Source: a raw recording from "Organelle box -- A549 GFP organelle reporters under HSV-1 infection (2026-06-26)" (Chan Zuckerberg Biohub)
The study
Live A549 human lung adenocarcinoma cells, each well carrying one GFP-tagged organelle marker, are left uninfected or infected with mCherry-tagged herpes simplex virus 1 at MOI 3 and imaged every 3 hours. The collection allows organelles to be compared with and without infection. For this marker there are 9 uninfected fields (well A6) and 32 infected fields (wells B6, C6).

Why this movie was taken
It is one field of the uninfected control. Top left: GFP-tagged CLTA, a marker for clathrin-coated vesicles (maximum projection, which may not span the whole cell depth). Top right: label-free phase, one plane. Bottom left: the virus's mCherry channel, one plane; no virus was added to this well. Bottom right: Hoechst (DNA), one plane. Spinning-disk confocal, 0.352 µm per pixel; 7 frames at 0, 3, 6, 9, 12, 15 and 18 h after virus was added to the infected wells. Contrast is fixed, with gamma 0.7; the brightest parts can saturate. Bleaching, drift and focus are uncorrected. Cells can move, divide or detach unseen between frames, and fields of one well may overlap. The recording was not chosen for its content and may be uneventful.

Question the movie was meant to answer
Without virus, do the distribution and brightness of the CLTA signal, the cells and their nuclei change over 18 h, and if so, how?

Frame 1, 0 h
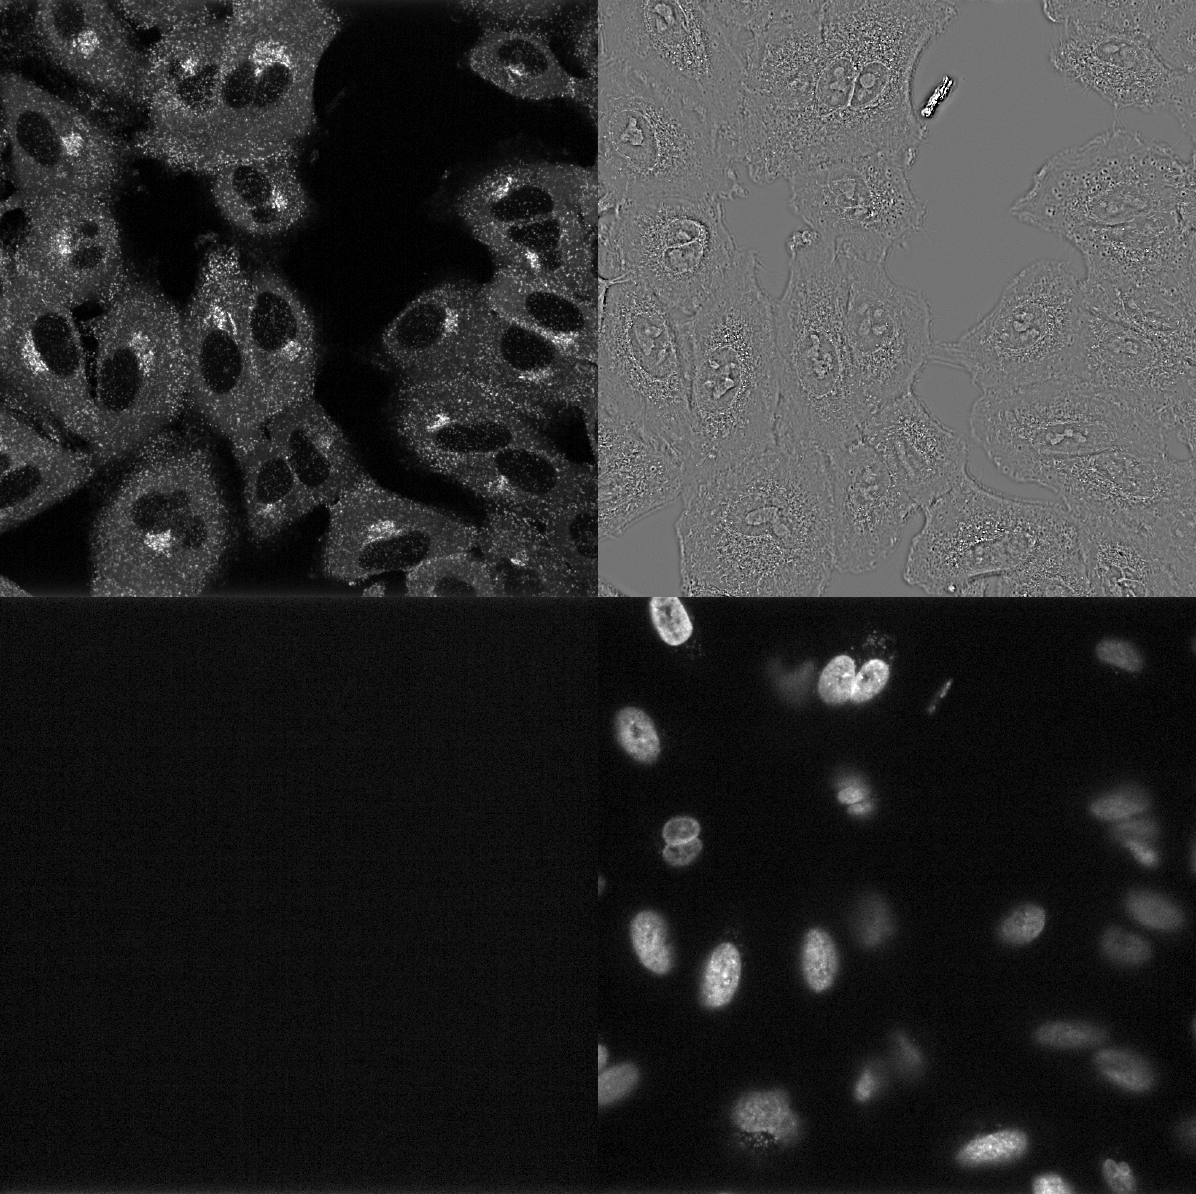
These A549 lung adenocarcinoma cells carry GFP-tagged clathrin light chain A, a subunit of the triskelions that assemble into lattices and bend membrane into coated vesicles. In other cells, clathrin works mainly in two places: at the plasma membrane, where it internalises receptors such as the transferrin receptor, and at the trans-Golgi network and endosomes, where it sorts cargo such as lysosomal hydrolases. CLTA also exchanges with a soluble cytosolic pool.

All three pools seem to be present now. Nearly every cell gathers CLTA in a bright cluster beside its nucleus, probably trans-Golgi and recycling endosomes; fine puncta, likely coated pits and endosomes, are scattered to the cell margins; and a diffuse cytoplasmic haze stops at the dark nuclei. The projection cannot separate surface pits from internal vesicles.

The cells are flat and spread in a patchy, subconfluent sheet with open space to move into. Their nuclei are smooth and oval with clear nucleoli, and I see no mitotic figures. Several nuclei lie closely paired or appear cleft, suggesting binucleate or lobed cells. Blurred, dim nuclei probably lie off the Hoechst plane. The mCherry channel is empty, as expected without virus. The control asks how much this organisation drifts over 18 h from migration, division and crowding alone.

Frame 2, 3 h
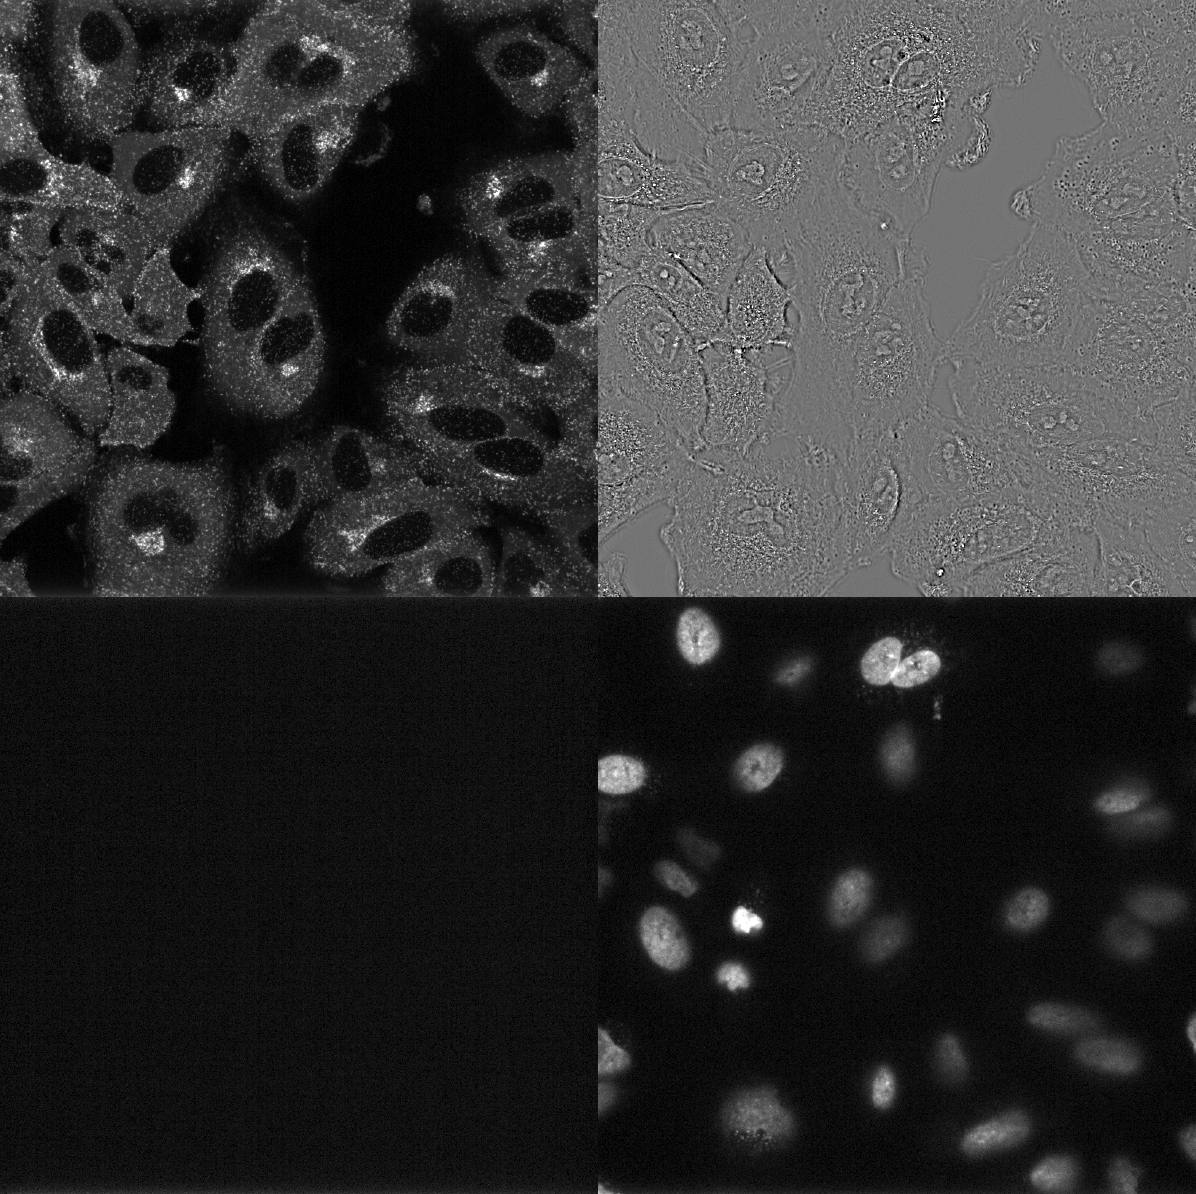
One cell in the left-hand group has probably just divided. The oval nucleus seen there at 0 h is gone, and two small, adjacent cells hold compact, lobed, intensely Hoechst-stained nuclei, as expected of chromatin still decondensing in telophase or very early G1. Division itself fell between frames, so parentage is inferred from position. Paired apoptotic cells could also have condensed nuclei, but these two are spread and intact, without blebs.

Both presumed daughters have scattered CLTA puncta but no strong juxtanuclear cluster. In other mammalian cells the Golgi is broken into a haze by metaphase and begins to reassemble at telophase (PMC4679863), so their trans-Golgi clathrin pool is probably still rebuilding.

Elsewhere cells migrate and spread. Two abutting cells beside the gap, each with its own nucleus and CLTA cluster, have moved together toward the open space, and the gap has narrowed. Just above the presumed daughters, a tightly paired nucleus has been replaced by two nuclei on either side of a sharp cell border, so it may have been two overlapping cells rather than one binucleate cell. Most interphase cells keep their perinuclear cluster, puncta and CLTA brightness; mCherry remains empty.

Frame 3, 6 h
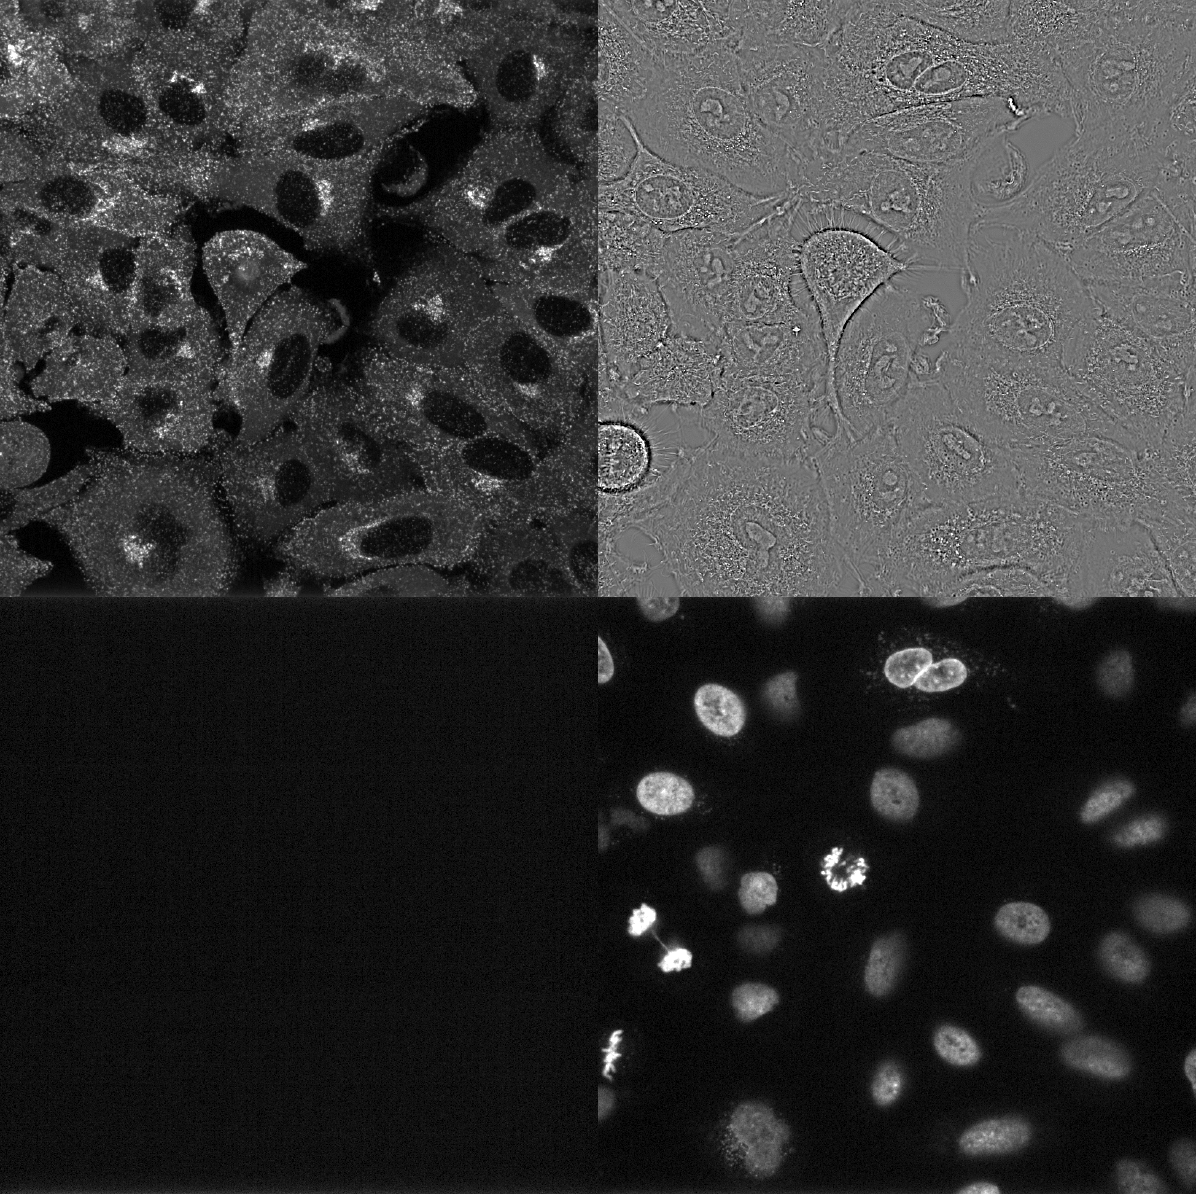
Mitosis is now the main cause of CLTA redistribution. The teardrop-shaped cell in the middle holds a ring of condensed chromosomes, probably prometaphase or metaphase seen down the spindle axis, and a rounded cell at the left edge has an edge-on metaphase plate. Both stay anchored by retraction fibres. The teardrop cell has lost its nuclear shadow and compact juxtanuclear cluster, leaving haze and scattered puncta. Within its chromosome ring sits a CLTA patch about twice as bright as the cytoplasm around it, probably spindle clathrin viewed end-on; in other cells clathrin binds and stabilises kinetochore microtubules (PMC13400153). Golgi remnants gathered at a spindle pole could look similar. Its neighbour remains in interphase.

In the left-hand group, an interphase nucleus has given way to two separated chromatin masses joined by a thin Hoechst thread, a chromatin bridge of late anaphase or telophase. The presumed 3 h daughters now probably have larger, decondensed nuclei and perinuclear CLTA, supporting early G1 over apoptosis.

Spreading and newly divided cells have closed much of the gap: uncovered area has fallen from roughly a quarter of the field to a tenth, though an open channel remains beside the teardrop cell. Other interphase cells keep their clusters, and mCherry stays empty.

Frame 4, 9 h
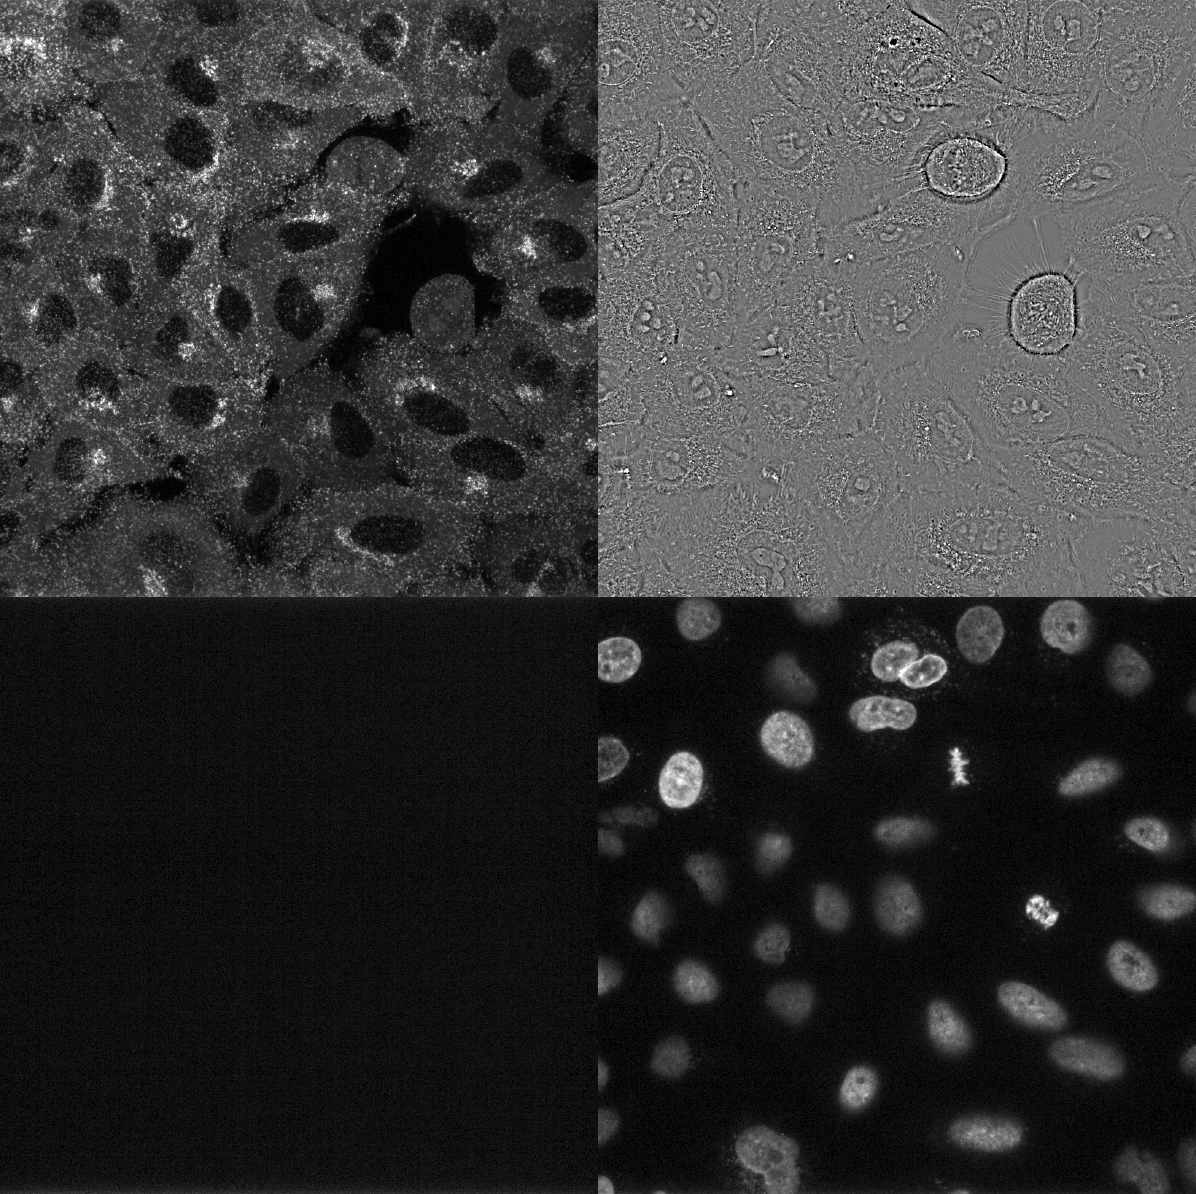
The 6 h mitoses appear to have finished, and two other cells have taken their place, so division keeps cycling CLTA between clustered and dispersed states. The ring-chromosome cell, the left-edge metaphase cell and the bridged chromatin pair are gone; smooth interphase nuclei now occupy their neighbourhoods, most with juxtanuclear CLTA. These probably include the daughters, implying re-spreading and trans-Golgi clathrin recovery within 3 h, although individual lineages are uncertain. The chromatin bridge is no longer detectable.

Two rounded cells flank the gap. One holds an edge-on metaphase plate, the other a clump of condensed chromosomes, probably a tilted metaphase plate. The latter likely arose from the interphase cell there at 6 h. Both have lost the nuclear shadow and compact cluster, leaving mostly haze. In the clump cell, however, two CLTA patches lie on opposite sides of the chromosomes, about 3–4 µm from them and some 40% brighter than the nearby cytoplasm. This arrangement fits clathrin on the two half-spindles, as described in other cells (PMC13400153). Retraction fibres around the rounded cells show that they have vacated substrate. Rounding has reopened the gap beside the clump cell, but spreading elsewhere outweighs it: uncovered area still falls, from about 10% to 6% of the field.

Other interphase cells keep their clusters, puncta and broadly similar CLTA brightness. mCherry stays empty.

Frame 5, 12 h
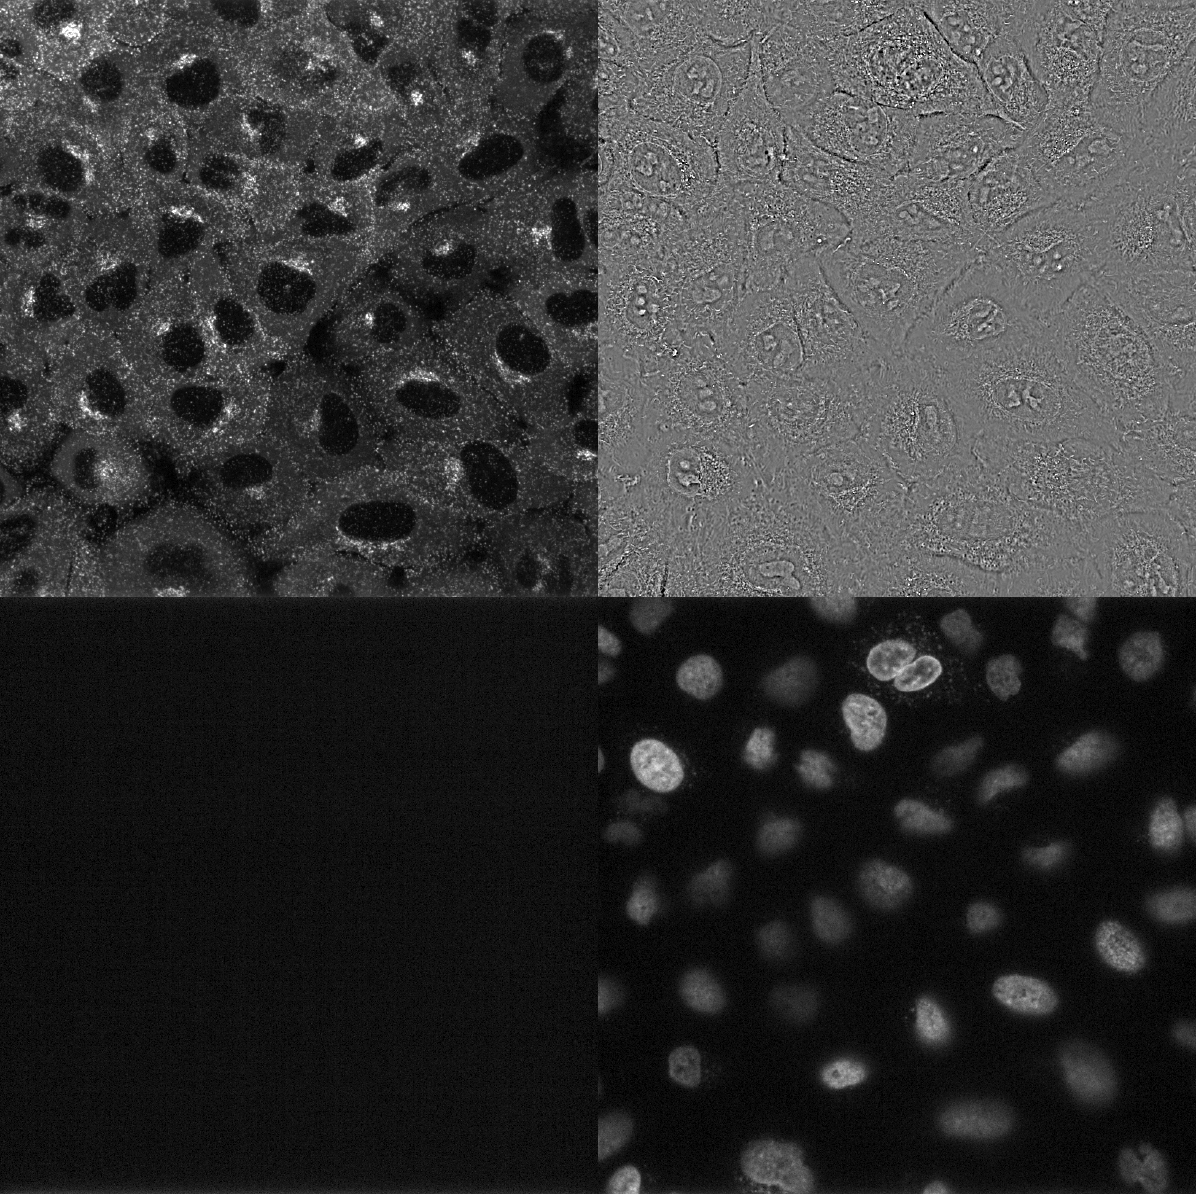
The two cells that were in mitosis at 9 h have probably divided, and their daughters have spread into the gap, leaving only narrow slits. Where each rounded cell stood there are now two flat cells with smaller interphase nuclei. These cells carry puncta, a nuclear shadow and juxtanuclear CLTA, so the trans-Golgi/endosomal clathrin pool has probably reassembled within 3 h.

Other divisions may have been completed entirely between frames. A large nucleus left of the gap has been replaced by two smaller, irregular ones, and two similar replacements appear near the top edge. Their folded outlines fit early G1 nuclei still expanding, although migration could produce some of these pairs. No clear mitotic figure remains.

The tightly paired nuclei near the top stay together, supporting a binucleate or lobed cell. At lower left, a cell has contracted and its CLTA looks brighter, probably because it is thicker; its nucleus is uncondensed, so this could be early rounding or simple retraction. Elsewhere CLTA organisation persists, and mCherry stays empty.

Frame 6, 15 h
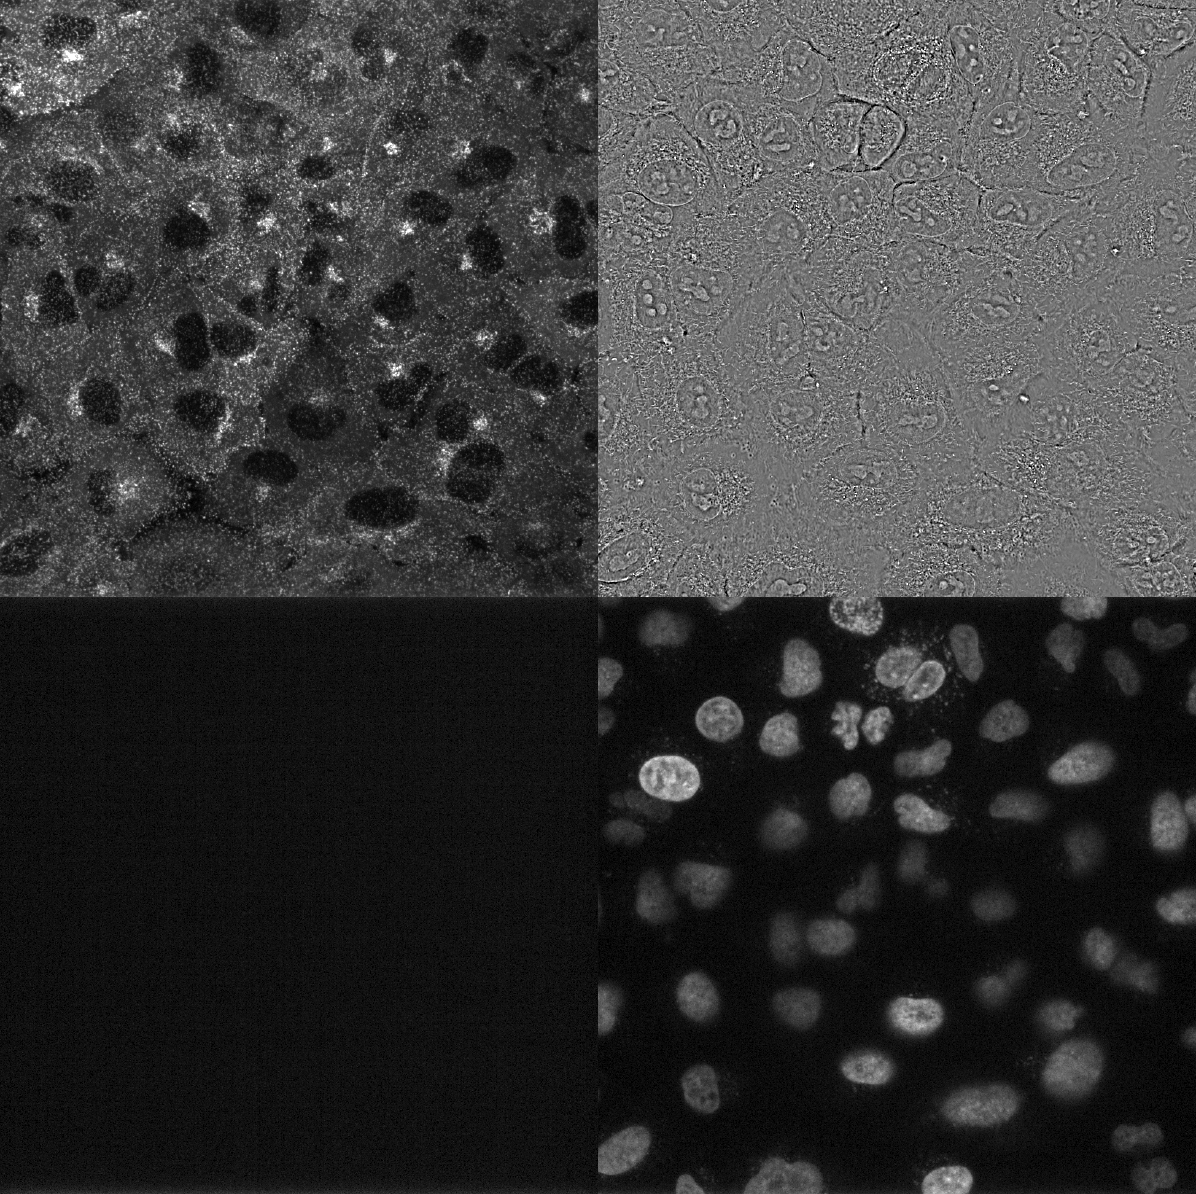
Division is now filling the sheet. Just below the tightly paired nuclei, one large interphase nucleus has given way to two small, lobed, intensely Hoechst-stained nuclei, separated in phase by a sharp new cell boundary. These are probably daughters in late telophase or very early G1; they carry scattered CLTA puncta without a strong juxtanuclear cluster, again suggesting the trans-Golgi pool has not reassembled.

Right of the former gap, two large oval nuclei have been replaced by about four smaller, irregular ones. Both cells probably divided unseen, although migration could contribute. Compact CLTA clusters already lie beside several of these nuclei. At the top edge, a nucleus with coarsely granular chromatin may be entering prophase.

The contracted lower-left cell has re-spread with a single interphase nucleus and a central CLTA cluster, favouring transient retraction over mitotic rounding. Only small slits remain between cells. Nuclear shadows fill in across the whole sheet at once, from about a third to half of cytoplasmic CLTA. A change this uniform probably reflects the focus or depth captured in the projection rather than clathrin moving over nuclei, with crowding at most contributing. mCherry stays empty.

